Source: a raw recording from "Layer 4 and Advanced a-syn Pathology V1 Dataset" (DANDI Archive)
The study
Alpha-synuclein preformed fibrils, which seed Lewy-like aggregates, were injected into mouse primary visual cortex (V1). Neuronal calcium was then imaged in vivo in layer 4 (3-6 months after injection) and, in other mice, at an advanced stage of pathology.

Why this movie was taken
It is one of many runs collected to follow V1 activity after injection; it was not picked for its content. It is a spontaneous activity run in a live Scnn1a-Cre:GCaMP8s mouse, 4 months after injection; the file does not say whether the mouse got fibrils or was a control. Two-photon imaging of GCaMP8s, mainly in layer 4 excitatory neurons; it brightens when they fire and does not label aggregates. Left: fluorescence at fixed contrast. Right: same field, dF/F from 0% (black) to +95% (white) against each pixel's 30th percentile in this clip, so steadily bright cells can look dark; fine speckle is noise and embossed edges are tissue motion. An excerpt (raw frames 1988-2587 of 3000 at 10 Hz), 4 raw frames averaged per frame: 150 frames, 0.4 s apart, 0-59.6 s. Rigidly aligned, smoothed; bleaching uncorrected. No stimulus times; scale not recorded.

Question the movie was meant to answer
What spontaneous calcium activity do the labelled V1 neurons show during this minute: which cells change, when, and how are changes distributed across the field?

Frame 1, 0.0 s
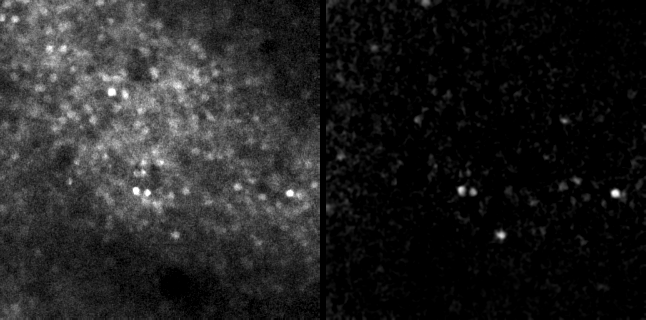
Layer 4 excitatory neurons of mouse V1 fill this field as small, densely packed cell bodies, set in a haze that probably comes from their GCaMP8s-filled dendrites and axons plus out-of-focus cells. In V1 generally, these neurons receive thalamic input and pass it to other layers. Without a stimulus, recurrent cortical input, ongoing thalamic drive and behavioural state still make them fire. Spikes open voltage-gated calcium channels, and calcium binding brightens GCaMP8s; the signal rises fast but decays more slowly, so each 0.4 s frame blends recent spikes. The round dark gaps among the cells are probably blood vessels, which carry no indicator.

The run asks which cells fire spontaneously, and when, four months after injection. Fibril seeding might alter excitability or synapses, but this animal's treatment is unknown.

At this moment activity is sparse. Four somata stand clearly above their own baselines: two close neighbours just below one dark gap, a more isolated cell below them, and one far to their side. The neuropil shows no matching rise, arguing against a population-wide event. Another very bright soma, in the dense cluster above the pair, is nearly silent in dF/F, so its brightness reflects a high baseline, from strong expression or persistently raised calcium, rather than a new transient.

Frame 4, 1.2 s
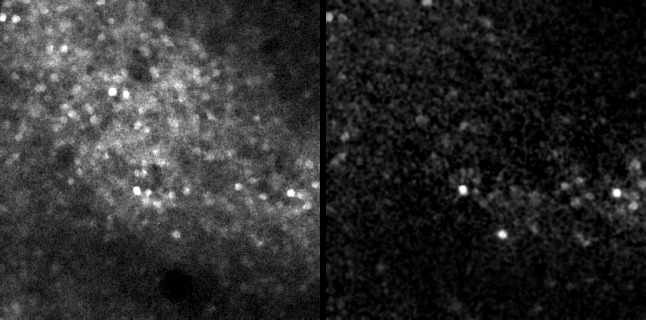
Activity is spreading from a few isolated cells to a weakly recruited local group. Around the strongly active soma at the field's side, several neighbours rise modestly from 0.4 s and stay raised, with two or three more joining beside it by 0.8-1.2 s. Faint neuropil signal also builds around them and, more weakly, through the dense cluster. This probably reflects shared recurrent or thalamic input raising firing slightly in many cells and their processes, although a small focus shift could contribute to the broad part.

The close pair separates: one soma dips, then climbs to its brightest at 1.2 s, so it has probably fired again, while its partner fades toward baseline. Their different time courses argue that proximity alone does not make them fire together. The side cell and the isolated lower cell stay high, which at GCaMP8s's decay rate suggests continued spiking rather than one brief burst. A soma at the far corner of the dense region also brightens by 1.2 s.

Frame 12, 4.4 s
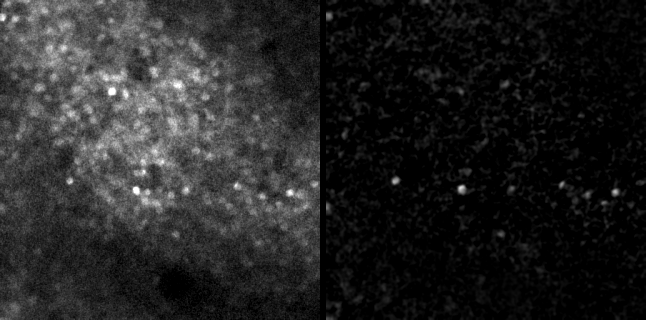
The local recruitment beside the side cell peaks and then proves brief. The side cell and most of its neighbours are brightest at 1.6 s, together with the surrounding neuropil, and the neighbours mostly fade by 2.4-2.8 s, as expected if a shared input ends and calcium is pumped out. The side cell dims but stays above baseline. The isolated lower cell declines more gradually, from 1.6 s to near baseline at 4.4 s; GCaMP8s's own decay is usually faster than this, so its firing probably tapered off rather than stopping at once. The far-corner soma also drops sharply by 2.8 s.

Meanwhile a previously silent neuron at the opposite edge of the dense cluster, just below the outer vessel, switches on by 2.4 s and holds its signal to 4.4 s, suggesting repeated spiking. The persistent member of the close pair dips at 2.8 s and partly recovers. Activity is thus passing between scattered cells, with no ordered wave. Weak diffuse signal lingers across the dense cluster until 4.0 s and drops abruptly at 4.4 s, which may partly reflect a focus shift.

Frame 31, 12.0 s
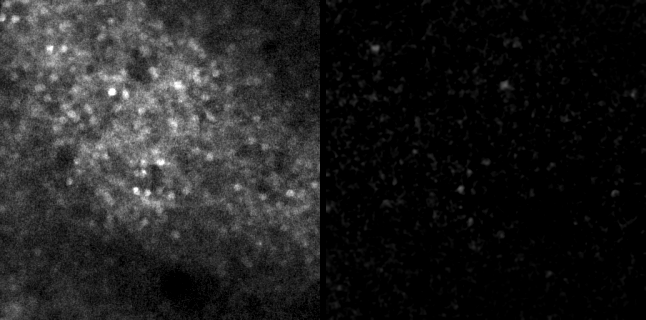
The network moves from scattered firing into another brief, weak field-wide rise, then a lull. The persistent member of the close pair fires hardest first, peaking around 5.6-6.8 s and fading by 8.0 s, while its partner rises only faintly at 5.6 s. The side cell and most of its neighbours decline over the same period, though one neighbour nearer the cluster flickers weakly at 6.4 and 8.0 s; the neuron at the opposite edge stays moderately raised until about 8.4 s.

From 5.6 to 8.4 s, diffuse signal grows across much of the field and a few somata in the dense cluster rise modestly, consistent with weak shared synaptic drive, perhaps arousal-related. However, the haze rises at least as much in part of the sparsely labelled tissue as in the cluster, and tissue motion smears somata at 6.8 s, so focus or brightness change could explain part of it.

By 9.2-9.6 s both the diffuse signal and most of the active somata are near baseline, so spiking in these cells has probably largely stopped. Some haze returns in the upper cluster at 10.8 s. Toward an upper corner, one soma brightens to about half the dF/F range at 11.6 s and is already fading at 12.0 s, while one in the upper cluster is modestly raised: sparse firing continues in other cells.

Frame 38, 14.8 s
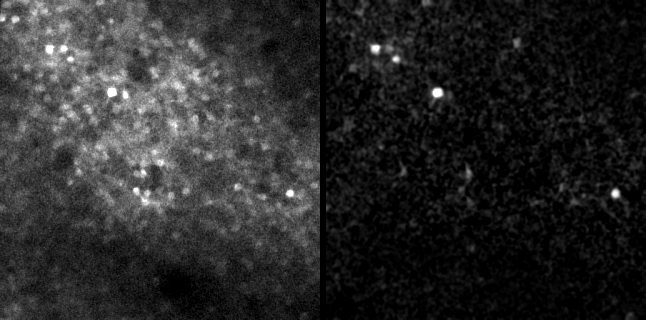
The network leaves its lull by recruiting a few neurons strongly rather than the whole population. The very bright, previously quiet soma in the dense cluster rises in two steps: it switches on at 12.8 s, holds about half of the dF/F range until 14.0 s, then jumps again at 14.4 s and reaches the ceiling by 14.8 s. The distant side cell ramps up over nearly the same period. Because GCaMP8s rises quickly, such stepped or two-second climbs suggest repeated or accelerating spiking. The first cell's high resting signal evidently leaves its indicator unsaturated and the neuron able to respond.

Near the upper corner, the soma that was raised at 11.6 s fades, then jumps at 14.4 s together with a close neighbour, in the same 0.4 s as the very bright soma's second step. Both brighten further by 14.8 s, while a third cell beside them rises only weakly. That shared onset suggests common input reaching both places, although one coincidence may be chance. The upper-cluster soma active at 12.0 s fades by 14.0 s.

The neuropil rises only faintly. Comma-shaped signals beside the outer and lower vessels at 14.8 s are distorted by tissue motion, so any firing there is uncertain.

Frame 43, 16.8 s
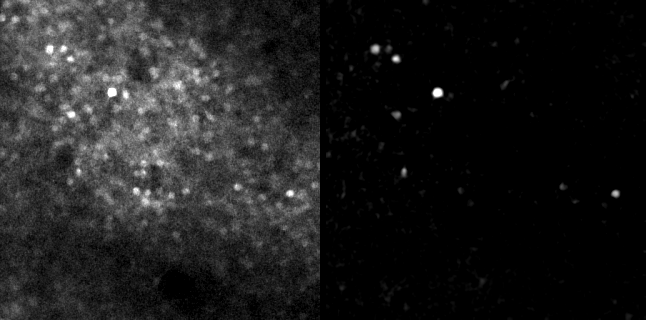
A newly active neuron fires a brief burst while the earlier ensemble keeps going. A soma below the very bright cell in the dense cluster is silent at 15.2 s, jumps at 15.6 s, then fades steadily to 16.8 s, with a time constant of about one second; a close neighbour rises more weakly in the same frame. A fast rise and slow fall fits a short volley of spikes followed by calcium clearance and indicator unbinding. The very bright soma instead stays at the top of the dF/F range, so it has probably kept spiking.

The upper-corner pair stays strong until about 16.4 s, as does the side cell until 16.0 s. Several neighbours of the side cell rise weakly at 15.2-16.0 s, then fade, repeating the brief local recruitment seen near the start. Beside the outer vessel, the signal that was comma-shaped at 14.8 s becomes a compact soma and strengthens until 16.0 s, so it includes real activity.

Background falls almost everywhere at 16.4-16.8 s, so a focus or brightness change probably exaggerates the late dimming.

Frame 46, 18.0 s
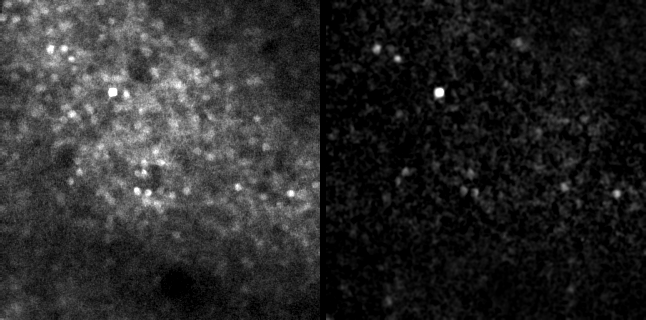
The ensemble is thinning to one dominant neuron while weak activity starts to return elsewhere. The very bright soma stays at or near the top of the dF/F range, now more than three seconds after its climb, so it is probably still spiking; clearance alone should have dimmed it much further. The soma below it nearly completes its decay by 17.6-18.0 s, with no sign of a second strong volley. The upper-corner pair declines gradually, suggesting that its firing is tapering off. The side cell dims until 17.6 s but turns upward again at 18.0 s, which suggests renewed spiking.

At 17.6-18.0 s, diffuse signal rises across most of the field, and several somata stand modestly above it: two just beneath the lower vessel, probably the opening close pair, another beside that vessel, and a neighbour of the side cell. Weak shared synaptic drive could explain this. However, the haze also lifts in the sparsely labelled tissue, so recovery from the earlier field-wide dimming probably contributes; the compact somatic rises are better evidence of firing.

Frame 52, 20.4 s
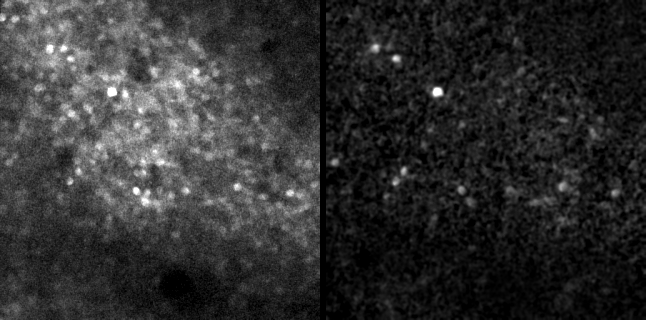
The network keeps one neuron firing persistently while others around it fire briefly. The very bright soma stays at the top of the dF/F range, about six seconds after its climb. That suggests sustained spiking, although the display ceiling hides any changes above it. A different soma, in the cluster's centre, rises faintly at 18.8 s, peaks at 19.2 s and is almost gone by 20.4 s: probably one short volley. It is not the cell that burst at 15.6 s, which lies closer to the outer vessel and is only weakly raised at this time.

The upper-corner pair was not simply tapering off: one member dims until 18.8 s, then rebounds by 20.0 s, probably with renewed spiking. The side cell recovers to a new peak at 18.8 s, then fades, while a neighbour nearer the dense cluster (the inner neighbour) strengthens, so activity there is shifting between cells. One member of the close pair persists as its partner weakens, again suggesting partly independent inputs.

A soma at the field's edge, beyond the outer vessel, also switches on by 19.2 s. At 20.4 s the neuron below the outer vessel that fired early in the clip becomes active again. Diffuse signal around the side group at 20.4 s could reflect weak shared drive or a small focus shift.

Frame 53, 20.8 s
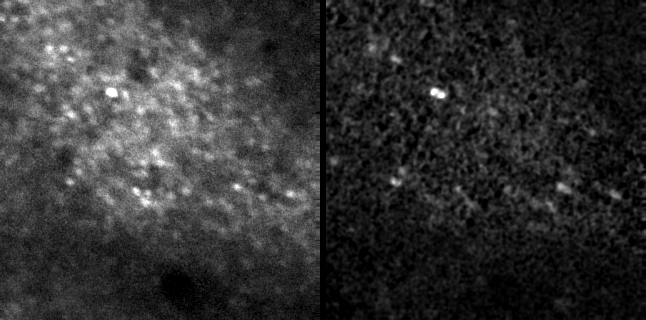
The brain shifts within this 0.4 s, probably because the animal moved, and no neuron clearly starts or stops firing. The very bright soma seems to gain an active twin, but several other active somata stretch along nearly the same diagonal: one of the upper-corner pair, the side cell and its inner neighbour. A shared displacement explains this better than a silent neighbour igniting beside each cell; averaging raw frames taken before and after the shift would draw one soma twice.

The very bright neuron probably remains strongly loaded with calcium, as it was just before, but this frame cannot prove it: its fluorescence is at the display limit even at rest, and in dF/F its light now falls on surroundings with dimmer baselines. The apparent fading of the upper-corner pair, the close pair and the edge soma may likewise be smearing. Movement and arousal can raise V1 activity, but no clear population-wide burst accompanies this shift. In other mice, layer 2/3 and layer 4 excitatory neurons were largely unresponsive to locomotion in darkness [PMC5030095]; this animal's movement and lighting are not recorded here.

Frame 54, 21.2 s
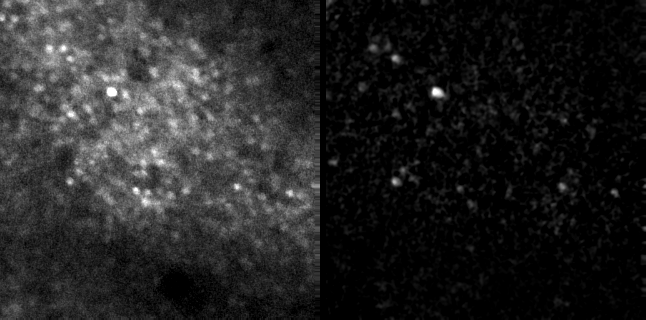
Part of the ensemble is still active once the brain settles, while several members drop out. The apparent twin of the very bright soma collapses back into one cell with a short tail toward the false position, and the outer-vessel neuron and the side cell's inner neighbour also become compact again. This supports the displacement explanation: a truly firing neighbour would fade over several frames in its own place.

The very bright neuron remains near the top of the dF/F range about six seconds after reaching it, so it is probably still spiking. One of the upper-corner pair is still clear and the outer-vessel neuron stays active. The other corner cell does not recover its earlier brightness, and the persistent member of the close pair and the side cell keep falling. Their dimming at 20.8 s was therefore not only smearing; they had probably stopped or slowed firing. The movement neither silenced the network nor visibly recruited the population.

Diffuse signal falls across the whole field within 0.4 s, even in sparsely labelled tissue. A drop that uniform probably reflects focus or brightness more than neuropil falling quiet, though weaker shared input could contribute.

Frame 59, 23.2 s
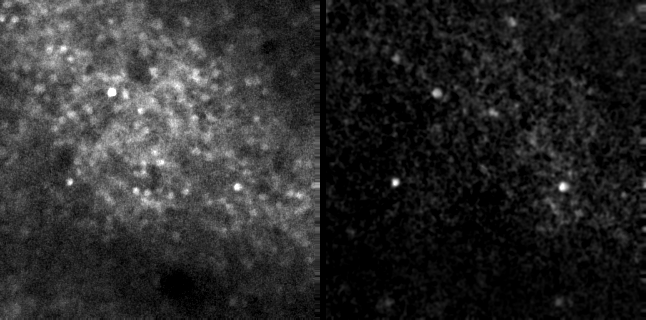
The ensemble changes its leading members: the very bright neuron slows as two distant cells strengthen. That soma leaves the top of the dF/F range around 21.6 s, drops by 22.4 s, then holds a moderate level. A fall followed by a plateau suggests reduced rather than ended spiking. In the upper-corner pair one cell fades out and the other persists faintly.

The neuron below the outer vessel dims at 21.6 s, then climbs from 22.0 s and stays high. On the other side of the field, the strengthening cell is the side cell's inner neighbour, which builds from 22.4 s and jumps to its maximum at 23.2 s. The side cell itself has fallen to near baseline, so leadership within this region has passed between neurons. The two overlapping rises could reflect shared drive, but the cells' earlier histories differ, so chance is possible.

From 22.4 s diffuse signal builds between the inner neighbour and the dense cluster, where another soma is faintly active at 23.2 s. The haze grows on that side but not around the outer vessel, favouring regional synaptic input, although a slight tilt in focus could contribute.

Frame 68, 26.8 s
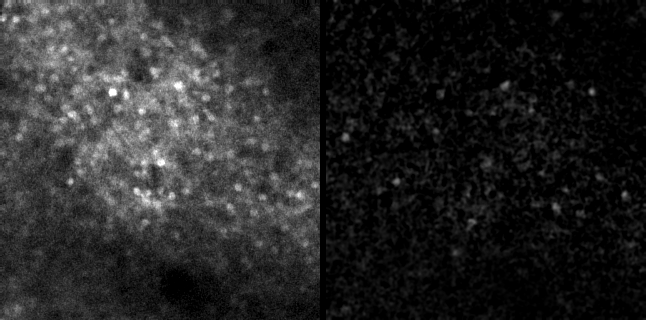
A brief burst of shared activity recruits neurons around the side group, while the side cell itself stays silent. By 24.0 s two neurons below the active inner neighbour have joined it, along with a soma immediately beside the silent side cell and another at the field's edge, while diffuse signal spreads toward the dense cluster, where a few cells rise modestly. A soma in the sparser tissue between the side group and the farther upper corner follows at 24.4 s and peaks at 24.8 s with a weaker neighbour. Clustered somata rising with the neuropil suggest common synaptic drive, but the staggered peaks and the side cell's absence suggest each cell also responds to its own inputs.

The inner neighbour is already fading as the others peak. The group declines through 25.6 s and is nearly quiet by 26.4 s, consistent with firing ending and calcium clearing. The soma beside the side cell and the one in the sparser tissue outlast it, the outer-vessel neuron tapers slowly, and a neuron at the opposite edge appears by 25.6 s.

The very bright neuron flickers at 24.4 s, then returns toward baseline, having been raised for about 12 s in all. Late field-wide darkening may partly be focus.

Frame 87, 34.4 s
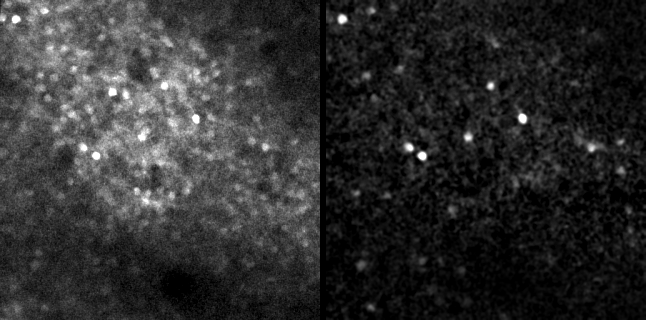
The network falls into its deepest lull, then recovers through a changing set of strongly active neurons. Around 28.0-28.8 s almost no soma stands above baseline, and strong somatic signals are absent until 30.4 s; diffuse signal is low even in sparsely labelled tissue, so a focus or brightness change probably exaggerates the quiet.

By 30.4 s a neuron in the cluster's centre and another at the extreme upper corner, beyond the earlier corner pair, fire strongly. The central cell falls to about a quarter of the dF/F range by 33.2 s and rebounds by 34.4 s; the corner cell also dims and recovers, suggesting separate bouts of spiking. Near the outer vessel, one neuron is raised from 30.0 s and strong by 32.0 s, and its neighbour joins by 32.8-33.2 s. Both then brighten, consistent with shared input or local excitation but different thresholds. A second neuron in the sparser tissue beyond the cluster jumps at 33.2 s and stays raised; the one there that fired at 24.8 s remains quiet.

By 34.4 s two more cluster cells are strongly active, one of them on the cluster's flank. With seven strongly active somata this is the largest ensemble so far, yet the neuropil recovers only modestly, so the stronger drive reaches selected neurons. The very bright soma stays near its baseline, showing that it need not lead each active period.

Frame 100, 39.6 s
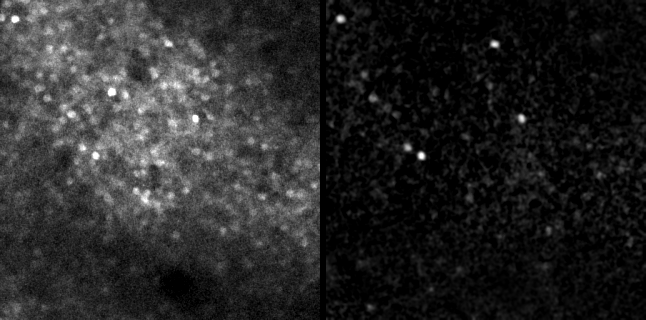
The active ensemble thins out again, with its neurons dropping out one by one rather than together. The soma in the cluster's centre weakens from 34.4 s and is almost gone by 38.0 s, as if a short bout of spiking had ended. A second cluster cell, nearer the upper vessel, dims by 36.0 s, partly recovers at 37.2-38.8 s and is weak by 39.6 s. The neuron in the sparser tissue beyond the cluster, which had joined at 33.2 s, also fades by about 37.6 s; the side cell plays no part and stays at baseline.

By contrast, the flank soma, the extreme-corner neuron and the pair beside the outer vessel stay near the dF/F ceiling until about 38.0 s. Clearance alone should have dimmed them sooner, so they probably kept spiking. The pair then separates as one member fades faster, suggesting that any shared drive does not fix how long each cell fires.

Meanwhile a faint neuron at the cluster's upper border brightens sharply between 36.8 and 38.0 s and remains strong. Its rise as others fade, without a matching neuropil increase, argues for selective input. Broad darkening at 39.6 s may exaggerate the final decline.

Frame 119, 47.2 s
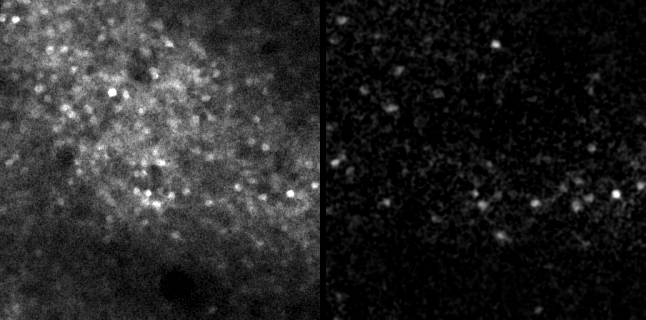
The network drops into another lull, then reactivates in two stages with a different set of neurons. The previous ensemble winds down first: the flank soma and the pair beside the outer vessel fade through 42.0 s and are weak by 43.2 s. From 40.8 s the pair's weaker member is often the brighter of the two, further evidence of partly independent firing. Diffuse signal around the lower vessel at 40.8 s soon collapses. The lull is field-wide, so a focus or brightness change probably deepens it.

By 44.8 s a soma on the cluster's outer side fires strongly beside a weaker neighbour, and the edge soma beyond the outer vessel lights up. The outer-side soma then decays to 47.2 s, while the upper-border neuron recovers, suggesting a second bout of spiking.

Activity then shifts toward the side group. A member nearest the cluster is already strong at 44.0 s. The side cell is moderately raised from about 44 s and strong by 46.0 s, its first strong activity since about 19 s. By 47.2 s several neighbours, the isolated lower cell, one member of the close pair and a cell just below it are raised. This ensemble overlaps the opening one, so these cells may share recurrent or thalamic input, but it is not a replay: the close-pair cell that led at the start stays silent, and its formerly weaker partner is raised instead.

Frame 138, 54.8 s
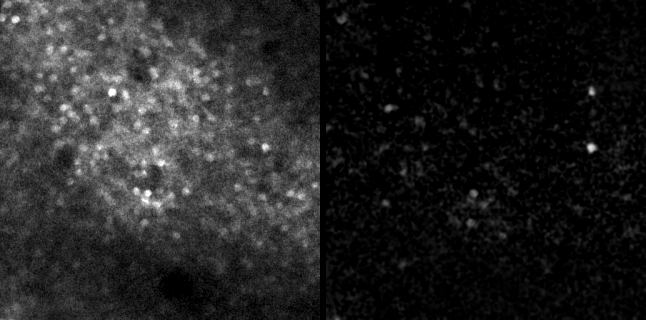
The regional ensemble shuts down, and activity passes to different neurons. The side cell's neighbours mostly fade first, by about 48.8 s. The side cell itself dims through 49.6 s and is low by 51.2 s, consistent with firing ending and calcium clearing. The upper-border neuron also declines.

By 51.2 s the outer-side cluster soma that burst at 44.8 s, and had kept a modest signal since, strengthens again beside a briefly raised neighbour, and a cell near the outer vessel lights up. The first peaks around 52.4 s, while the second is already fading, suggesting a longer bout of spiking and a shorter one. The edge soma also flickers at about 52.0 s. Diffuse signal rises around them, so weak shared drive may contribute.

Two neurons in the sparser tissue between the side group and the farther upper corner then take over. One jumps close to the dF/F ceiling at 52.4 s; its partner peaks about a second later. These are the cells that fired separately before, one at about 33-36 s and the other at about 25 s, so they can be driven apart as well as together. Both persist at 54.8 s while the neuropil falls quiet, favouring selective input. Streaked edges at 53.6 s indicate tissue motion, so a focus shift may deepen that quiet.

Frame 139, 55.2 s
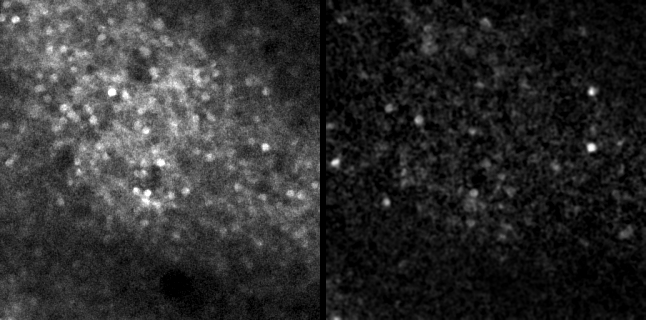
The network adds several scattered neurons to the two already active in the sparser tissue, which stay near the dF/F ceiling and so are probably still spiking. The clearest newcomer is a soma at the field's edge, beyond the outer vessel: it goes from undetectable to strong within 0.4 s and also appears in raw fluorescence. That speed fits a fresh volley of spikes. A second soma below the same vessel strengthens from a faint signal, and a cluster neuron turns from a blurred patch into a compact, moderately bright cell, although sharper focus may help there. A few others rise weakly, while a soma below the lower vessel fades, so recruitment is selective.

Diffuse signal returns across the field, even in sparsely labelled tissue. This supports the earlier suspicion that a focus or brightness change deepened the quiet at 54.8 s; a weak shared synaptic input may add to the rise but cannot be separated here.

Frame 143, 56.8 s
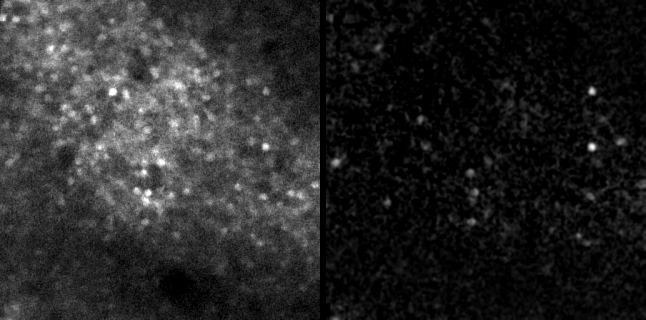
The network keeps its two sparse-tissue neurons running while the cells that joined at 55.2 s weaken and a small group around the lower vessel becomes modestly active. The pair stays near the dF/F ceiling more than three seconds after becoming strong, with the member nearer the upper corner somewhat the weaker, so both are probably still spiking. The edge soma holds until 55.6 s, then falls to a modest level by 56.4 s, fitting a short volley followed by calcium clearance. The soma below the outer vessel and the compact cluster neuron fade more slowly, mostly by 56.8 s, suggesting tapering firing.

Near the lower vessel, the soma beneath the close pair that had faded by 55.2 s recovers slightly at 56.0 s; it sits closer to the pair than the isolated lower cell, which shows only flickers. A soma on the vessel's flank rises gradually and stands out at 56.4 s, while one close-pair member stays modestly raised. Shared local input is possible, but the staggered onsets argue against a single synchronous burst. Background darkens and edges streak at 56.8 s, so motion or focus exaggerates the final quiet.

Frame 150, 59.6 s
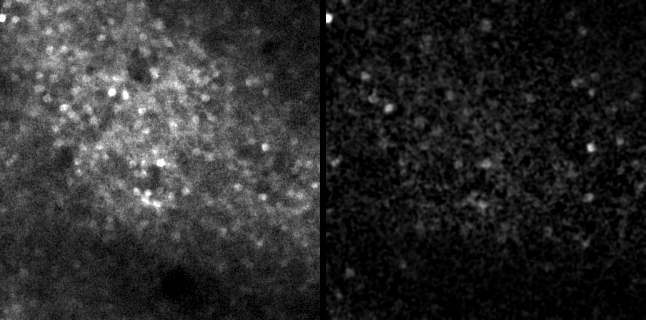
The active ensemble turns over again as the clip ends. The sparse-tissue pair separates: the member nearer the upper corner fades from about 57.2 s and is faint by 58.8 s, while its partner dips only slightly and is still strong at 59.6 s, probably still spiking, so shared drive does not fix how long each cell fires.

The group around the lower vessel fades by about 58.4 s. Beyond the outer vessel, the edge soma had not finished: it rebounds at 57.2-57.6 s, probably with a second volley, then decays. The neuron at the dense region's far corner, which took part in the opening seconds, rises from a faint signal at 56.8 s to the dF/F ceiling by 58.4 s and holds there, also brightening in raw fluorescence, suggesting sustained spiking.

In the cluster, a soma just above the lower vessel flashes at 58.8 s and fades as two cells on the outer side, one of them the outer-side soma of 44.8 s, strengthen. From 58.8 s haze rises with somata beneath the lower vessel, more in the labelled tissue than in the dark tissue below, favouring weak shared input, though focus recovery may contribute.

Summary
Layer 4 excitatory neurons in V1 combine thalamic and recurrent cortical input. When they spike, calcium enters and GCaMP8s brightens, then fades as calcium is cleared. Over this minute, small, changing sets of neurons were active for under one to several seconds each, with no ordered wave; no more than about seven somata were strongly active at once, and usually about two. The close pair, the isolated lower cell and the side cell led the opening, with side neighbours and a weak, broad neuropil rise peaking at 1.6 s and a second weak rise at 5.6-8.4 s. The very bright soma was raised from 12.8 to about 24.8 s and strongest from 14.4 to 21.2 s, for part of that time with the upper-corner pair and the side cell. Around 23-25 s the side group fired again, led by an inner neighbour while the side cell was silent. A cluster, corner and outer-vessel ensemble, the largest, fired at about 30-40 s. The side cell returned at 44-49.6 s. A sparse-tissue pair dominated from 52.4 s, and a far-corner neuron held the dF/F ceiling from 58.4 s. Lulls came near 9-12, 26-30 and 41-43.6 s, probably deepened by focus or brightness changes. Selective input to neurons probably shaped most events, with weak shared drive at times.

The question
The movie answers this partly. It shows clearly that spontaneous activity is sparse, scattered and shifting: leadership passes between neurons, though some, such as the side cell, return (0, 15, 19 and 46 s), while most labelled somata stay near baseline in any one frame. Activity is sometimes regional, as in the side group at 24 and 47.2 s. Onsets and durations are readable to about 0.4 s for strong cells. Weak, field-wide changes are not settled, because motion, focus and brightness changes mimic them (20.8-21.2 s, 53.6 s) and they also appear in sparsely labelled tissue. The dF/F ceiling hides peaks, and the baseline can hide steadily active cells. One minute of one field may not be typical: a second run from the same mouse, showing other cells, had up to 18 somata strongly active at once. Spike counts, the cause of the activity and any fibril effect cannot be determined from this clip.

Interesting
1. The very bright neuron combines high resting fluorescence with about 12 seconds of raised signal, seven of them strong, yet is near baseline for most of the rest. It could express more indicator, or have raised calcium or excitability, possibly from stress. Fibril-seeded mice have shown raised spontaneous activity in layer 2/3 of somatosensory cortex nine months after injection [PMC8643497], but this mouse's treatment is unknown. The activity is well supported; the cause is not. Targeted recording, a calcium-independent co-label and post-hoc aggregate staining in fibril and control mice would help separate these.

2. The side region is recruited repeatedly (0.4-1.6, 15.2-16.0, 23-25 and 44-47.2 s), but with changing members: the side cell is strong in the first, second and fourth episodes and silent in the third. These cells may share thalamic or recurrent input that reaches different subsets each time. I am fairly confident of the recurrence, less of the cause. Correlations across the full recording, tested against shuffled data with motion and neuropil removed, then thalamic silencing, would test this.

3. Neighbours differ in how tightly they are tied. The outer-vessel pair rises and falls together closely (correlation about 0.9 over the clip), yet starts and fades at slightly different times (30-43 s). The sparse-tissue pair fires together from 52.4 s, but each had fired alone earlier (about 25 and 33-36 s) and they end separately. Shared input may start firing while private input, intrinsic properties or inhibition set its length. This is tentative, from few examples; faster imaging and paired recordings could test it.

